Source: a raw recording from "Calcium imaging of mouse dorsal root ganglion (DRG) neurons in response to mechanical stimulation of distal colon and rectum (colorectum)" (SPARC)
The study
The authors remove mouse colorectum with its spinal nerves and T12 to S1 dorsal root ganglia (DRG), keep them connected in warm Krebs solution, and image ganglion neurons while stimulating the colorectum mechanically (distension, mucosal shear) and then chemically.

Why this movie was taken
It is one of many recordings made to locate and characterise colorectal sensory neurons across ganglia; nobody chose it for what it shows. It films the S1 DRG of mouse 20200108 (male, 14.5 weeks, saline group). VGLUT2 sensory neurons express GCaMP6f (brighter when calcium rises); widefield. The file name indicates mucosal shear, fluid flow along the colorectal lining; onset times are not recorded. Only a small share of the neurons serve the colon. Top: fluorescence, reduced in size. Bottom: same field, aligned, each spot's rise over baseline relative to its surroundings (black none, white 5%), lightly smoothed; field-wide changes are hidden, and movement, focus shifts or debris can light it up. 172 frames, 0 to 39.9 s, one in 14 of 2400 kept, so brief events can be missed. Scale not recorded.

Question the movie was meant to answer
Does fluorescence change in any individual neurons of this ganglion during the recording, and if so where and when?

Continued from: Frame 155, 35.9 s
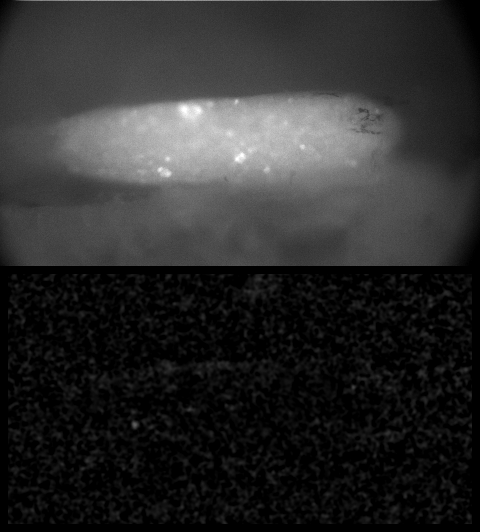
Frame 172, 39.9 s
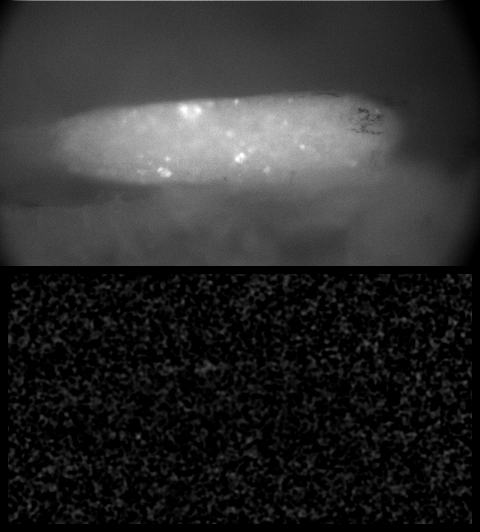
The near neighbour of the tapered-end cell fires in short, separated bouts and then goes quiet, leaving the ganglion without a clear responder as the recording ends. Its soma keeps a compact rise through 36.9 s, loses it by 37.3 s, regains a weak spot at 37.8 s and a clearer one at 38.5 s, then falls to noise by 39.2 s. Falls within about 0.7 s fit calcium clearance after a few spikes, so its sparse firing was broken by pauses. A faint spot between about 38.5 and 39.4 s lies just beside the first neuron but is not centred on it, so it is a weak sign of another cell or slight movement rather than a restart. The final map is grainier and could hide weak rises. The upper-edge band still follows the tissue border, favouring movement.

Over the whole recording, five somata between mid-ganglion and the tapered end responded strongly, mostly from 5 to 25 s, each with its own rhythm; a sixth fired weakly from about 20 to 31 s, and the tapered-end cell's near neighbour fired alone after that. That selectivity and clustered onset fit colorectal input, probably with adaptation, but without shear timing spontaneous discharge cannot be excluded.

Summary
Spikes from peripheral endings travel along sensory axons; when they invade DRG somata, calcium channels open and GCaMP6f brightens. The ganglion was nearly quiet at first, with weak, second-long rises in the first neuron, beside the brightest mid-ganglion cell, and probably in a dim soma just below that cell. The first neuron responded strongly from about 5 s. By 7.9 s, four more somata had joined: the tapered-end neuron, its near neighbour, the blurred neuron and the small soma nearer mid-ganglion. They then rose and fell out of step. The first neuron lost its signal by about 15 s, probably through adaptation or weaker drive, and briefly restarted around 16 s. The tapered-end neuron stayed active with fluctuations until about 25 s and then remained silent. A late-recruited neuron, on the other side of the brightest cell from the first, fired weakly from about 20 to 31 s. The near neighbour fell silent at 25 s, restarted at 30 s, peaked around 32 s and fired in short bouts until about 39 s; no clear responder remained at 39.9 s.

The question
The movie answers this clearly for location and approximately for timing: individual neurons do change. Five somata between mid-ganglion and the tapered end begin strong rises between about 5 and 7.9 s; all five are visible at 9.1 s. Three remain active at 15.2 s. At 24.0 s the tapered-end neuron persists and a sixth responder is active; from 31 to 39 s only the near neighbour clearly fires. The upper-edge signal, which rises at 12.6 s and again at 16.3 s while the tissue is still, is probably a partly hidden soma, and the broad lower-edge patch from 6 to 18 s a deep one, but neither resolves into a round cell. Drifting signals outside the ganglion are not neurons. In five other recordings of this ganglion, three labelled as probable distension and two as shear, the first and tapered-end somata respond in all five and the other three early responders in some. That makes colorectal input likely for this group. The movie still cannot show whether shear caused a given burst, and brief or weak events could be missed.

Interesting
1. The responders keep separate rhythms, as when the tapered-end neuron and its near neighbour change oppositely at 9.1 s. Their fluctuations between 9 and 22 s show no positive correlation, so I am confident of the mismatch, less so of its cause: uneven flow, different adaptation or spontaneous bursting. Repeated, time-stamped shear with no-flow controls and single-fibre recording would separate these.

2. The late-recruited neuron climbs slowly and evenly, unlike the bursting cells, and it is silent in the five other recordings. It could have a high threshold, a receptive field reached late, or firing unrelated to the colorectum. Tracing it in all 2400 frames, then probing the colorectum locally, would test this.

3. The first and tapered-end somata respond in recordings labelled for both shear and probable distension. An earlier study of this preparation found no S1 afferents answering both stimuli (PMC6513768), so either such cells exist here, or flow also stretched the wall, or some firing is spontaneous. Recordings with pressure and flow traces would decide.

